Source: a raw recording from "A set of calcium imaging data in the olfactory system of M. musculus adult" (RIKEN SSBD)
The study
In vivo two-photon GCaMP imaging of sensory neuron cell bodies, their axon terminals in glomeruli, and mitral/tufted cells, comparing activity during nasal airflow and during odors at several dilutions.

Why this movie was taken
It is one recording of many, not chosen for what it shows, and may be uneventful. A living, tracheotomized mouse receives artificial sniffing (one cycle per 0.6 s, inferred) and guaiacol 1:1000 (inferred from the file label) for 12 s. Onset is not recorded; about 55 s is inferred from other trials of the series, so the end would be near 67 s. Indicator: GCaMP3 in mitral/tufted cells (dendrites in glomeruli, inferred). Both panels show the same 326 x 24 µm strip, 0.66 µm per pixel. Top: gray fluorescence, fixed contrast. Bottom: dF/F against the mean of 48-53 s, blurred 4 µm: black no change, red +30%, yellow +80%, white +150% or more, blue -25%, cyan -50%. 297 frames, 0.094 s apart, each the mean of 3 scans, covering 48.0-75.9 s of an 81 s recording. Motion and bleaching are uncorrected; detector offset is not subtracted. No structure is labelled.

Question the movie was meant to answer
Does fluorescence in this strip change around the odor period or with the sniff cycle, and if so where, when and in which direction?

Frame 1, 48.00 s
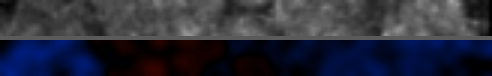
Mitral and tufted cells, the output neurons of the olfactory bulb, probably fill this strip with their GCaMP3-labelled dendritic tufts. The fluorescence forms about four mottled patches, some 55-80 µm across and separated by darker gaps. That suits neighbouring glomeruli, with the gaps perhaps being unlabelled juxtaglomerular cells or vessels, though nothing here confirms those identities.

From other work, each glomerulus collects axons of sensory neurons sharing one odorant receptor. These release glutamate onto the tufts, calcium enters, and GCaMP3 brightens. Periglomerular and short-axon cells inhibit the tufts, so an odor can also lower calcium below its resting level. Airflow alone can drive some sensory neurons, which respond to mechanical force as well as to odorants, so artificial sniffing may already pace these cells every 0.6 s. Guaiacol, expected near 55 s, will test which glomeruli are excited, suppressed or unaffected on top of that rhythm.

For now the tufts are in their pre-odor state, within the baseline window. One end patch sits modestly below its own mean, its neighbour is slightly above in spots, and the remaining patches are slightly below. Glomeruli at different sniff phases could produce this, but so could ongoing activity, noise or small tissue movement; one frame cannot decide.

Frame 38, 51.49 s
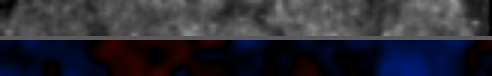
The mitral and tufted cells are already being driven once per artificial sniff, before any odor. In both end patches, and more weakly in the patch that adjoins one of them, GCaMP3 swings up and down about every 0.6 s, six cycles in all. The swing from trough to peak is about 14% in one end patch, 12-14% in the other and 7% in that adjoining patch, but only about 3% in the broad patch between. All the rhythmic patches peak together, near 48.3, 48.9, 49.5, 50.1, 50.7 and 51.3 s, and the low values at 48.00, 50.9 and 51.5 s are troughs of this cycle.

The period matches the sniffing, and the swing stops at patch borders, so these are probably glomeruli whose sensory axons differ in their response to airflow. In other work, sensory neurons and mitral/tufted cells also lock to sniffs without odor [PMC7378796]. Sniff-linked tissue movement could add a little, but it should not spare the broad patch, and bright, dim, flat and edge tissue within a patch swing by similar fractions. No patch shows sustained excitation or suppression yet.

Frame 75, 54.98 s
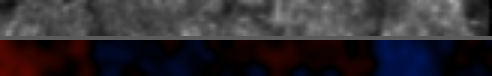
The tufts keep following airflow, sniff by sniff, and still show no odor response as guaiacol's expected onset arrives. The opposite end patch keeps swinging by about 15% every 0.6 s around a nearly constant mean. It is low at 52.1 s and high at 54.9-55.0 s because these times fall in a trough and on a peak, so the last elevation is an ordinary airflow peak rather than first excitation by guaiacol. The two end patches and the patch between them and the broad tissue rise and fall together, not independently.

One glomerulus does change its level. From about 52.8 s the other end patch loses some 5% of its mean: its peaks, which had reached 8-11% in several earlier sniffs, now barely pass baseline, and its troughs deepen to about 11-13% below. The loss mostly stops at the patch border, so its tufts probably share a weakened input or more local inhibition. Spontaneous change in excitability is equally possible, and a small focus shift is not excluded. The drop begins more than 2 s before any odor response, so guaiacol is an unlikely cause.

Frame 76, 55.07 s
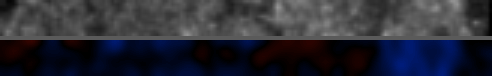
The tufts show no odor-evoked change over this single 0.09 s step; they are moving down the falling side of an airflow cycle. The opposite end patch drops from about 4% above its mean to about 1% below, continuing the decline from its peak at 54.88 s. That is the pace of every earlier cycle, so calcium being cleared after a burst of airflow-driven input explains it better than noise or movement.

The end patch whose mean level had already fallen reaches the trough of the same cycle, about 9% below baseline across nearly its full width, while its neighbour stays within 1-2% of its mean. Its low value is therefore the sum of the slow drop that began near 52.8 s and the sniff trough. It cannot be credited to guaiacol. Weaker sensory input or local inhibition remain possible reasons for the slow part.

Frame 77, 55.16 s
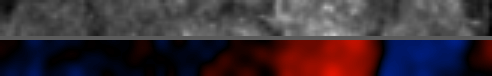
The tufts of one putative glomerulus, the patch beside the low end patch, are suddenly and strongly excited. Within one 0.09 s step, GCaMP3 fluorescence goes from near baseline to about 20% above it across nearly the whole patch. Its bright spots intensify in place, so a sideways shift is unlikely, although a focus change is not excluded. Such a fast, patch-wide rise suggests that mitral and tufted cells sharing one input fired together, probably as sensory axons released glutamate and calcium entered their dendrites.

The timing fits guaiacol's inferred arrival. In this patch every earlier airflow peak stayed at or below about 7%, over some eleven sniffs, so airflow alone is now an unlikely cause. The end patches are still in the trough of their airflow cycle, so this glomerulus is also firing ahead of them. The low end patch shows a sharp border with it, and its dip came first, so this burst cannot have started that dip through lateral inhibition. The opposite end patch remains slightly below its mean.

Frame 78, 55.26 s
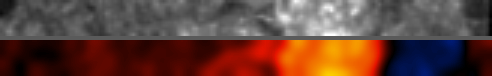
The tufts in the excited glomerulus keep loading with calcium: GCaMP3 climbs from about 20% to about 55% above baseline, averaged over the patch, in one more 0.09 s step. Two successive large rises rule out flicker. A focus change is now less likely, since the adjoining end patch stays below its mean behind a sharp border. Sensory axons are probably still releasing glutamate within the same sniff, with the tufts' own spiking adding calcium.

The tissue on the other side of the excited patch has joined in, reaching about 20-30% over some 35 µm, including the dim gap. Stray light from the bright tufts may contribute, but the low end patch shows no matching halo, unless its own drop hides one. Weaker input to neighbouring tufts is therefore plausible. The broad patch beyond is up about 9% and the opposite end patch about 5%. The low patch's dip is slightly shallower, so this burst has not visibly deepened it.

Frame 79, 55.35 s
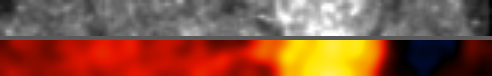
The tufts across the rest of the strip are now being recruited, about 0.1-0.2 s after the first glomerulus. Over some 160 µm beyond the excited patch, out to the opposite end, GCaMP3 climbs from about 10% to 20-30% above baseline. Stray light from the bright patch cannot easily explain this, since distant tissue rises as much as some nearer tissue. In hindsight, the faint elevation at 55.26 s was probably the start of this rise. Weaker or later sensory input within the same sniff would fit; in other work, glomeruli differ in onset latency. A small focus shift could still add a shared component.

The first glomerulus reaches roughly 80-100%, but its climb is slowing, as if its calcium is nearing a peak for this sniff or the indicator's rise is levelling off. The low end patch returns most of the way to baseline, so its tufts show no sign of deepening lateral inhibition; weak excitation or the shared component may be offsetting its dip.

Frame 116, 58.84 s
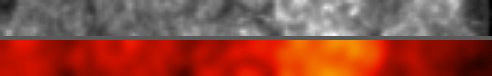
The tufts now fire in bursts, one per sniff, riding on a sustained response to guaiacol. In the first-excited glomerulus GCaMP3 peaks at about 91% above baseline at 55.45 s and 102% at 56.02 s, then at 85, 74, 71 and 68% on the next sniffs, falling to 62% and later about 35% between them. Each burst of sensory input thus adds calcium before the last has cleared, and part of the plateau is this summation. The broad patch peaks on the second sniff at about 68% and falls to about 40%; the opposite end patch reaches 49% and declines only to about 41%.

The adjoining end patch crosses baseline by 55.45 s, gains about 16% on the first sniff and 39% on the second, and peaks at 47% at 57.34 s before varying between 31 and 39%. It is recruited a little later rather than suppressed, and its pre-odor dip is overcome within one sniff.

Repetition over six sniffs, with glomerulus-specific declines, favours guaiacol over a chance burst or a shared focus shift. The decline could come from sensory neuron adaptation, as in [PMC4585128], or from circuits in the bulb, as in [PMC8474650]; the tufts alone cannot tell.

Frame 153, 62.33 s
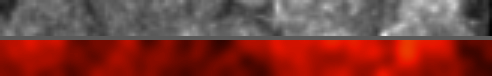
The glomeruli keep bursting with each sniff while guaiacol is probably still present, and their envelopes decline slowly. In the first-excited tufts the peaks ease from about 64 to 54% above baseline and the troughs from about 34 to 24%, so each sniff still adds some 30%. The broad patch goes from about 37% to 29% at its peaks, and the opposite end patch from about 38% to 32%. This fits partial adaptation, in sensory neurons or in the bulb.

The end patch climbs to its highest odor-period peak, about 50% at 59.88 s, with a sharp outer border, then falls to about 30% by 62.1 s. One high peak after several near 40% suggests fluctuating excitability rather than slow build-up.

The two neighbours do not trade activity. The end patch simply peaks about 0.16 s later in each sniff, so it is high when its neighbour has already dimmed. Before the odor they peaked together, so guaiacol has separated their timing: probably faster, stronger sensory input to one and later input to the other. Local inhibition delaying the end patch is possible, but nothing here shows it.

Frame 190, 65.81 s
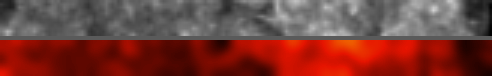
The first-excited glomerulus has reached a steady state: every sniff lifts its GCaMP3 to about 50-57% above baseline and every pause lets it fall to about 21-27%. Neither value changes much over some six sniffs, so adaptation has nearly levelled off while the axons still deliver a fresh burst each time. One spot stays brightest through the peaks, perhaps a more active tuft or one with more indicator.

The end patch keeps losing ground. Its peaks go from about 28% to 19% at 63.5 s, return to 28% at 64.1 s and settle near 21%, with troughs falling to about 8-13%. It still peaks later in the sniff than its neighbour. The opposite end patch declines from about 31% to 21% at its peaks, but its swing barely shrinks, so airflow is still driving it as before the odor. The broad patch eases to about 12-22%.

Bright structures hold position, making sideways movement an unlikely cause. Glomeruli therefore adapt to the same odor at different rates, which could reflect their sensory neurons or their local circuits. No odor-off response is evident yet.

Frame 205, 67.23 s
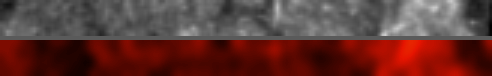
The first-excited glomerulus fires its last two full bursts, then misses one. Its tufts reach about 50% above baseline at 66.20 s and 49% at 66.77 s, with a trough of 20% between, just like the preceding sniffs. After 66.77 s they dim along the usual course, losing about half their signal in 0.3 s, but go on through the usual floor to about 11% at 67.23 s, when a new rise was due. This decay is as fast as in every earlier cycle, so it needs no focus movement: it is what calcium and GCaMP3 do when no further input arrives.

The end of guaiacol, inferred near 67 s, probably removed that drive; one late or weak sniff would look the same so far. The end patch stays at about 20-24% through its expected trough while its neighbour collapses, so its tufts are holding activity that they would normally lose at this phase. Release from inhibition is one guess. The opposite end patch follows its ordinary cycle down to about 7%, and the broad patch stays near 10-17%.

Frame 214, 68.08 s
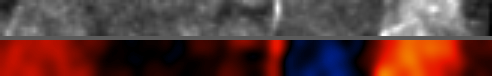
The first-excited tufts have lost their odor drive and now fall below their airflow baseline. They reach baseline at about 67.6 s and are about 7% below it by 68.08 s, 10% at the patch core. Two sniffs pass without a renewed rise, so a late or weak sniff no longer explains the collapse; guaiacol's inferred end does. Since baseline was taken during airflow, the undershoot may be lost airflow-driven activity, through fatigued axons or inhibition.

The end patch does the opposite: its tufts climb from about 23% to 49% at 67.61 s, then pulse near 36-40%. This rise precedes the neighbour's undershoot and matches its largest response during the odor, which would fit an odor-off response. The thin process beside the suppressed tufts also brightens, from about 14% to 19%. Three other guaiacol trials of this series show the same three-way pattern, so a chance focus step is unlikely. In other mouse work, glomeruli active during and after an odor also tend to differ, with the pattern inverted [PMC13066794].

The opposite end patch peaks near 26% at 67.52 s and again near 21%, showing that sniffing continues. The broad patch sinks to near baseline.

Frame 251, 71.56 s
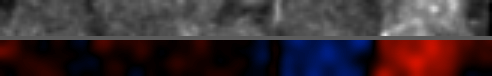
The first-excited glomerulus stays suppressed after guaiacol's inferred end, while the after-responses elsewhere decay. GCaMP3 in its tufts sits about 8-10% below baseline, 10-13% at the core, through about six sniffs. Its sniff rhythm has nearly vanished too, to about 2% per cycle against 7% before the odor, while both end patches still pulse by about 12%. Losing both mean level and rhythm fits a loss of airflow-driven input. In other work, suppressed mitral/tufted calcium was usually matched by reduced glutamate input [PMC8059884], but lasting local inhibition could also do this.

The end patch's peaks fall from about 41% at 68.75 s to about 27% from 69.8 s, and its troughs from about 20% to 16%. The suppression does not ease as this activity wanes, which weakens lateral inhibition scaled to it. The opposite end patch keeps its rhythm as its mean returns to near baseline, which a shared bleaching or focus change would not leave so selective.

The thin process makes a response of its own. It brightens smoothly to a maximum around 68.4-69.0 s, hardly pulsing, and is back near baseline by about 71 s. It may be a dendrite or axon of a cell excited after the odor; its identity is unknown.

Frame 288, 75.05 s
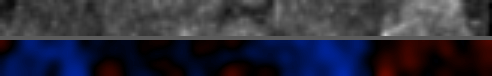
The end patch's tufts have nearly finished their after-response, while their first-excited neighbour remains suppressed. The end patch still pulses with each sniff, but its peaks shrink from about 28% at 71.76 s to 22, 18, 16 and then 8-10% above baseline, and its troughs from about 9% to baseline. Its excess drive, whether rebound or delayed excitation, has run down over several seconds, leaving mostly the airflow rhythm.

The neighbour stays about 8-10% below baseline about 8 s after guaiacol's inferred end, with no clear recovery and almost no rhythm. Because this outlasts most of the end patch's extra activity, ongoing lateral inhibition from those tufts is an unlikely cause. Reduced airflow-driven input, through fatigued or presynaptically inhibited axons, remains a guess.

The opposite end patch oscillates between about 4-8% above and 4-9% below baseline, close to its pre-odor range. Its low values at 72.6-72.7 and 75.05 s are troughs of the sniff cycle, not late suppression. Its return to this rhythm shows that airflow and its sensory input are intact, and makes general bleaching or loss of focus a poor explanation for the neighbour's deficit.

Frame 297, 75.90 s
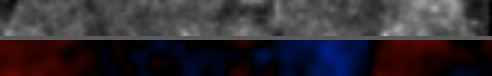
The tufts at both ends of the strip pulse together with the sniff, while the first-excited glomerulus stays suppressed. The opposite end patch rises to about 6% above baseline at 75.35 s, falls to about 7% below at 75.63 s and is back at about 6% at 75.90 s. That 0.57 s spacing continues its regular airflow cycle at close to its pre-odor size. The end patch rises from about 4% to 23% at 75.35 s, then falls to baseline by 75.82 s. This pulse is larger than the several before it, so its tufts are still excitable and probably vary from sniff to sniff.

The first-excited tufts remain about 6-10% below baseline at every phase of the sniff, with changes of only a few percent. Their suppression is therefore not a sampling effect. Since airflow still drives both end patches, the deficit belongs to this glomerulus: its sensory axons, or inhibition acting on them or on the tufts, have not recovered, and the movie cannot say which.

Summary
Mitral and tufted cells receive glutamate from sensory axons in glomeruli, while local interneurons can restrain them; GCaMP3 reports the resulting calcium in their tufts. From 48 to 55 s airflow alone paced the tufts every 0.6 s: about 12-14% per sniff in the two end patches, 7% in the patch that later responded first and 3% in the broad patch. At 55.16 s that first glomerulus was suddenly excited; the broad and opposite end patches followed about 0.1 s later and the adjoining end patch slightly after them. Each then burst once per sniff. The first glomerulus peaked at 102% above baseline at 56.02 s and settled to swings between about 20-25 and 50-55%; the broad patch fell from 68% to about 15-20%. The end patch reached 39% by the second sniff and 50% at 59.88 s, then declined. After a last burst at 66.77 s the first glomerulus collapsed, crossed baseline near 67.6 s and stayed about 8-10% below it to the end at 75.90 s, almost without rhythm. The end patch rose to 49% at 67.61 s and decayed over several seconds. Sensory drive, adaptation and local inhibition probably combined, but the movie shows only the tufts' output.

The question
The movie answers both parts. For the odor period, fluorescence rises throughout the strip, most in the first glomerulus (from 55.16 s, maximal near 56 s). After the inferred end, that glomerulus goes below baseline while its end neighbour rises (67.6-68.1 s), and its deficit persists at 75.90 s. Three other guaiacol trials of this series show the same pattern, though attribution to guaiacol still rests on inferred timing and there is no odor-free trial. For the sniff cycle, the answer is yes: a 0.60 s rhythm runs through the whole recording. It is strong in the end patches before, during and after the odor, grows from 7 to about 31% per sniff in the first glomerulus during the odor, and nearly vanishes there afterwards (about 2%). Sniff-linked tissue movement may contribute a little, but it cannot easily differ so much between neighbours.

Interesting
1. The first glomerulus stays below its airflow baseline for over 8 s and also loses its sniff rhythm, while airflow still drives both ends. This suggests lost airflow-driven input, through fatigued or presynaptically inhibited axons. I am sure of the deficit, unsure of the cause; suppressed mitral/tufted calcium was usually matched by reduced glutamate in other work [PMC8059884]. Imaging axon terminals and tufts together, with airflow stopped in some trials, would test this.

2. The end glomerulus and a thin process beside the suppressed tufts give after-responses near odor end, the process rising smoothly to a maximum around 68.4-69 s. Off responses inverted relative to the odor response are known in mouse bulb [PMC13066794]. I am fairly sure these are neural, since all four trials repeat them; whether release from inhibition causes them is unknown. Varying odor duration and blocking GABA receptors locally would help.

3. Before odor the rhythmic patches peak together, but during guaiacol the first glomerulus peaks about 0.16 s before its end neighbour and 0.1 s before the rest, in every trial. Odor thus seems to set each glomerulus's timing within the sniff. I am fairly sure of the shift; a different balance of input strength, latency and inhibition could produce it. Sniff-aligned trials at several dilutions, with axon imaging, would separate these.

